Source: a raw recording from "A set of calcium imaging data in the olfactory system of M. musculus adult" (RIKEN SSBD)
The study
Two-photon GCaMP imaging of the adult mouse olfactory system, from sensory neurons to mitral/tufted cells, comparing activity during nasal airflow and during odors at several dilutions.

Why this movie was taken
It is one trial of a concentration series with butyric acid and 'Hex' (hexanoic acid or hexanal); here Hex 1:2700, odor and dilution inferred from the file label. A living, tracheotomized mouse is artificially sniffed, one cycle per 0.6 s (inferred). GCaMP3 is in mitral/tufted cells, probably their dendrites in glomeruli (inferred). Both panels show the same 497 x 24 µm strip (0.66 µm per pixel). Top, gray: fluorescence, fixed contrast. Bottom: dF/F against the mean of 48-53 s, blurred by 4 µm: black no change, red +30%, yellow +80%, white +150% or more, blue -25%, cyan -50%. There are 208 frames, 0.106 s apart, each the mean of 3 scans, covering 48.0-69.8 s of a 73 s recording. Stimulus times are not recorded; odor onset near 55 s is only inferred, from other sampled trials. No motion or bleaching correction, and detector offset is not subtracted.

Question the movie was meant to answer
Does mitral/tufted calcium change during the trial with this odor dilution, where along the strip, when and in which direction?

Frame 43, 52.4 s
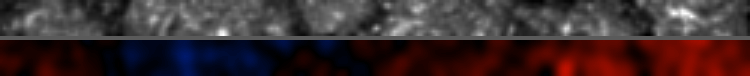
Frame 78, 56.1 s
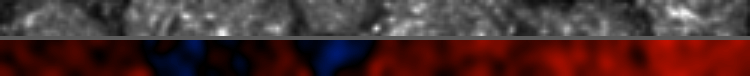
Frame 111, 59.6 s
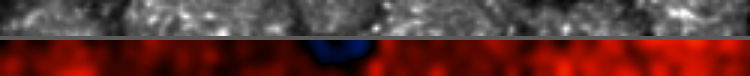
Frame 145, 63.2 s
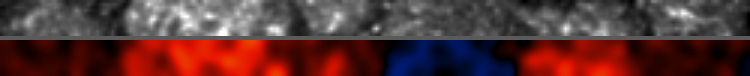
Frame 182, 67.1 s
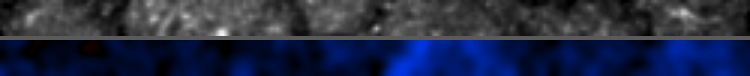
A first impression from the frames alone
Puncta at the edge of the fourth glomerulus stay raised while its tuft loses its excitation. From about 58.5 to 61.7 s a few compact spots hold a clear dF/F increase. The main one coincides with a bright punctum in the gap between the third and fourth patches; another lies inside the fourth. Meanwhile the surrounding fourth tuft weakens, and by 61.7 s it is partly below baseline. At 62.3 s small raised spots remain inside an otherwise suppressed patch. The notes treat the fourth patch as one unit. These spots could be juxtaglomerular or external tufted cell bodies, or thick dendrites, whose calcium clears more slowly or which are inhibited less than the tuft. If they are inhibitory cells expressing the sensor, they could be a source of the later suppression, but cell type is not known here.

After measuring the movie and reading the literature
Two spots in one glomerulus fluctuate together
In all three hexanoic/hexanal trials in one mouse, three tiny spots in and beside one relay unit of the olfactory bulb stayed active for seconds while the rest of that unit faded, and two of them, about 37 micrometres apart, fluctuated together more closely than any other of 1,759 spot pairs, so they may be parts of one nerve cell.

What would settle this report's main inference, tracing the spots in depth or labelling the cell, cannot be done with these data. What follows comes from one mouse, one field, one glomerulus and five trials.

A glomerulus is where dendrites of the mitral and tufted cells of one receptor channel meet their input, and its mean signal is often read as one unit. The first reader saw that patch 4 is not uniform: a few spots stay bright while the tuft fades.

That is correct. Late in the odor, the three spots exceed all 44 non-overlapping patch spots of their size in 9 of 9 punctum-trials over three Hex dilutions; with early amplitude divided out, in 5 of 9. The hold is therefore partly larger gain and partly later fading. Motion and saturation are negligible.

The butyric trials are the useful control. Patch 4 is then suppressed during the odor and rebounds after it; B and C dip with it and all three puncta rebound about twice as strongly. So the spots belong functionally to glomerulus 4, and they are not the source of its inhibition. But in this rebound they do not clearly outlast the patch (0 of 2): the late hold is seen only with Hex. After Hex most spots also sink to or below baseline, less deeply than the patch.

Slow clearance is unlikely, because the spots pulse with each sniff until late (3 of 3 Hex trials). Widths of 3.4-5.5 µm favour neurites over somata (inference).

Beyond the first note, B and C, about 37 µm apart, share fluctuations that the patches do not explain. They are the top pair of 1,759 bright-spot pairs in the strip (.49 against .19 for the best pair without A, B or C), in 5 of 5 trials above every time-shifted control. Motion, edge rows, global signal and local background do not remove it. One cell with two branches is the simplest reading, but coupled sister cells could do the same, and the two spots lag the patch differently. I put one cell at 50%. A is linked only weakly and is not claimed.

Could the processing make this? Each frame averages 3 scans and the panel is lightly smoothed over a few µm; this can widen spots and blunt fast timing, but cannot join spots 37 µm apart. The 48-53 s baseline scales amplitudes, and the unknown offset affects dF/F size; an added offset did not change the counts. The excerpt ends at 69.8 s, so later recovery is unseen.

Diverse timing of sister cells is known (PMC6597857, opened). What is left as new is a small case inside the tuft: spots that hold for seconds, and a pair that can be matched by activity.

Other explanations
- Coupled sister cells instead of one cell for B and C: 40%. Fits the shared fluctuations and explains the different lags; cannot be separated from one cell without tracing.
- Slow calcium clearance: 7%. Puncta keep pulsing with sniffs late in the odor, and late/early ratio is above 1 in 6 of 9 punctum-trials.
- Cell bodies (external tufted, periglomerular): 15%. FWHM 3.4-5.5 µm is small for a soma of about 8-10 µm (established knowledge), but a thin optical cut is possible.
- Inhibitory cells causing the later suppression: under 5%. In 2 of 2 butyric trials patch 4 is suppressed from 55.2 s while B and C are lowered too.
- Gain or neuropil dilution only: explains the larger amplitude. It fits B and C fairly between butyric trials (R2 .77-.92) and worse between Hex trials (.56-.83), with late Hex underpredicted. The gain model is rough: it also misfits A between butyric trials (R2 .32-.68), so its misfit alone is weak evidence.
- Shared lag or nonlinearity: partly real; it removes about a quarter of the B-C correlation, not all.
- Neurites of another patch: patch 5 gives about -.2 with B and C in Bua 1:300; patch 2 is weak in Hex (.25-.64). Patches outside the field are untested.
- Strip-edge artefact (B and C lie near opposite edges): other edge spots give -.06 to .10 with B or C.

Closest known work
Nearest: PMC6597857 (opened). Sister superficial tufted cells of one glomerulus differ in inhalation-linked rise time and duration from each other and from the glomerular signal. Same: within-glomerulus diversity, artificial inhalation, GCaMP. Left as new here: the outliers are small neurite-like spots inside the tuft, their hold lasts seconds over many sniffs while the tuft falls towards or below baseline, and two of them share residual activity.
- PMC5890244 (opened): sister M72 mitral/tufted cells have diverse excitation and inhibition; spike recordings, awake mice.
- PMC12236928 (opened): sister cells are more alike within than across glomeruli; fits the shared sign here.
- PMC3578271 (opened): ON, OFF and inhibited juxtaglomerular cells near their parent glomerulus; dye and cell bodies; bears on the soma rival.
- PMC3610170 (opened): sniff-locked glomerular mitral/tufted dendrite signals; the passages read treat the glomerulus as the unit.
- PMC6397951 (search result only): glomerulus-specific juxtaglomerular latencies.

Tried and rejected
Went against the reading: (1) relative hold above all patch spots in only 5 of 9 punctum-trials. (2) In the butyric rebound puncta do not clearly outlast the patch: 67-69.5 over 62-64 s ratios .30, .35, .33 against .29 in Bua 1:300; .31, .43, .54 against .46 in Bua 1:8100. (3) The overlapping-spot ranking gave only 0.8 SD for C in Hex 1:900 and A in Hex 1:8100. (4) The gain model trained on one Hex trial also misfits another, and misfits A within butyric. (5) Lags and squares cut B-C from .66 to .49 and A's links to .05-.34. (6) Baseline-only high-passed B-C .06-.37; null max .12 for the mean. (7) B and C lag the patch differently.

Rejected: motion or saturation as cause, patches 2, 3, 5, 6 as owner, puncta as source of inhibition, A as an established third branch, the rule that all bright puncta outlast neuropil (the ten other bright patch-4 spots mostly decline). One script section crashed, so butyric rebound onset times are not reported.

